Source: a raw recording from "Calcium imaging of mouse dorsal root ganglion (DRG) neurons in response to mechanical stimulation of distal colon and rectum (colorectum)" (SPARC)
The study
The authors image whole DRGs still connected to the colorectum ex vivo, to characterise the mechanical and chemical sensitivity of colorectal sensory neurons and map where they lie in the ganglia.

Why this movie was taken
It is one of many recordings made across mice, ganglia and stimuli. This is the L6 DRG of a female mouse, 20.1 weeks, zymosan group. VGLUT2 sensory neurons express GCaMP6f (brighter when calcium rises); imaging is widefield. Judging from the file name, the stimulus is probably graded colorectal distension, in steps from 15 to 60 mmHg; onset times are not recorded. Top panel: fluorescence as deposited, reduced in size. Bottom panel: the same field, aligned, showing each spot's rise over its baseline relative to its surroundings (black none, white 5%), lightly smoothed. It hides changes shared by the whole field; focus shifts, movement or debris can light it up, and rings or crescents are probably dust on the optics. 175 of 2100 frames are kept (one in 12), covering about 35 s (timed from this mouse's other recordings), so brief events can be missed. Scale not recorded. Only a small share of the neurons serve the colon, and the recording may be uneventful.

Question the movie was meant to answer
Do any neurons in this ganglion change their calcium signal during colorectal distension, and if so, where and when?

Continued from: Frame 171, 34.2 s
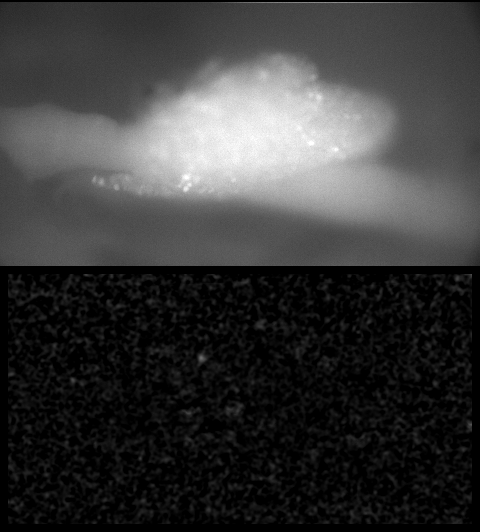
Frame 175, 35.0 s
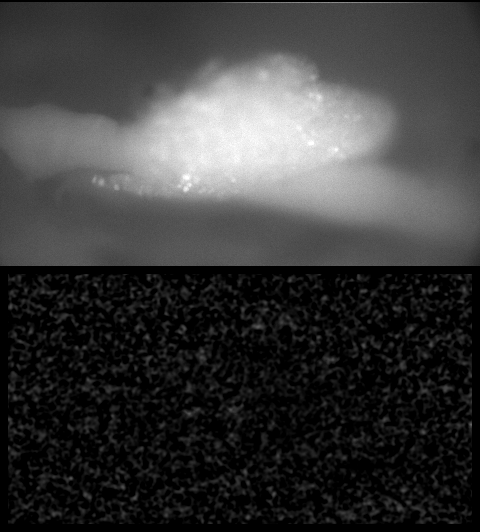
The fourth neuron, on the upper flank, may be starting to clear its calcium, and no other cell fires as the recording ends. Its soma-sized rise is near 1.4% at 34.2 s, slightly dimmer at 34.6 and 34.8 s, and barely separable from the speckle at 35.0 s. The slow part of that fade would fit sparse spiking that stops and lets pumps catch up. The last step is less trustworthy, because speckle strengthens everywhere at 35.0 s, including outside the ganglion, as it did in the very first frame. The plateau may have been ending, but full clearance is not shown.

The first, second and third neurons show no convincing rise, and the weak central patches stay at the crescents' sites, so they are probably dust. The ganglion has not been pulled for over four seconds, and its two pull-linked neurons are silent. That fits a colon at rest after its last pressure step, with afferents that fire as stretch is applied and not in its absence.

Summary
The L6 ganglion houses sensory neurons whose spikes, started by stretch in colonic endings or arising spontaneously, can invade the soma and admit calcium, brightening GCaMP6f. The attached ganglion was pulled four times, each further than the last: about 6.0 to 10.6, 12.5 to 17.2, 18.9 to 23.6 and 25.3 to 30.3 s. These pulls probably mark the pressure steps. A second neuron, near the upper margin, stirred weakly at the first pull, burst near 10.7 s late in it, and began larger bursts within half a second of the next three. A third, toward the rounded end, fired during the last three, peaking near 14.9, 20.3 and 27.0 s. Both faded while the pull was held. A first neuron, lower-middle, was active before any pull, loaded calcium until about 12 s, cleared it by 19 s and rose slightly again at 22.9 to 25 s. A fourth, on the upper flank, rose briefly at 13.3 s, climbed again by 16.7 s and stayed raised to about 34.6 s.

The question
Yes, probably: two neurons change calcium with distension. The second and third, close together in the upper ganglion, are best seen at 13.9 to 14.9 and 19.9 s, with the second clear again at 26.1 s. Their rises start at the pulls and fall while displacement is constant, so movement does not produce them. Both sites also respond in other recordings of this ganglion, to distension and to shear along the lining. The first and fourth neurons are real signals (9.3 and 24.1 s) but do not follow the pulls. The widespread lights at 28.6 s are displacement. Pressure was not recorded, so step timing is inferred from movement, which follows the same staircase in two other distension recordings of this ganglion; thresholds cannot be assigned. Silence elsewhere is not proof of inactivity, since deep or brief responses could be missed.

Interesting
1. The second and third neurons fire as the ganglion is pulled and fade while it is held. Responding to both distension and shear fits the muscular-mucosal class described in this preparation (PMC6513768). Confidence is fairly high for the timing, moderate for the class. Synchronised pressure and full-rate imaging, with repeated single steps, would test adaptation and threshold.

2. The third neuron starts with the second but peaks about a second later. A shared stretch stimulus reaching endings with different dynamics explains this more simply than coupling between cells, though neuron-to-neuron coupling does rise after colonic inflammation (PMC4602093). Confidence is moderate; gap-junction blockers and stimulating one cell alone would separate these.

3. The first neuron was active before the first pull and silent during most of the two largest, and the fourth kept a plateau of over 15 s through pulls and releases. Spontaneous firing, a lasting calcium shift or non-colonic origin could explain them; confidence is moderate to low. Unstimulated recordings, retrograde tracing from the colon, and tetrodotoxin plus a NaV1.8 blocker would test this.

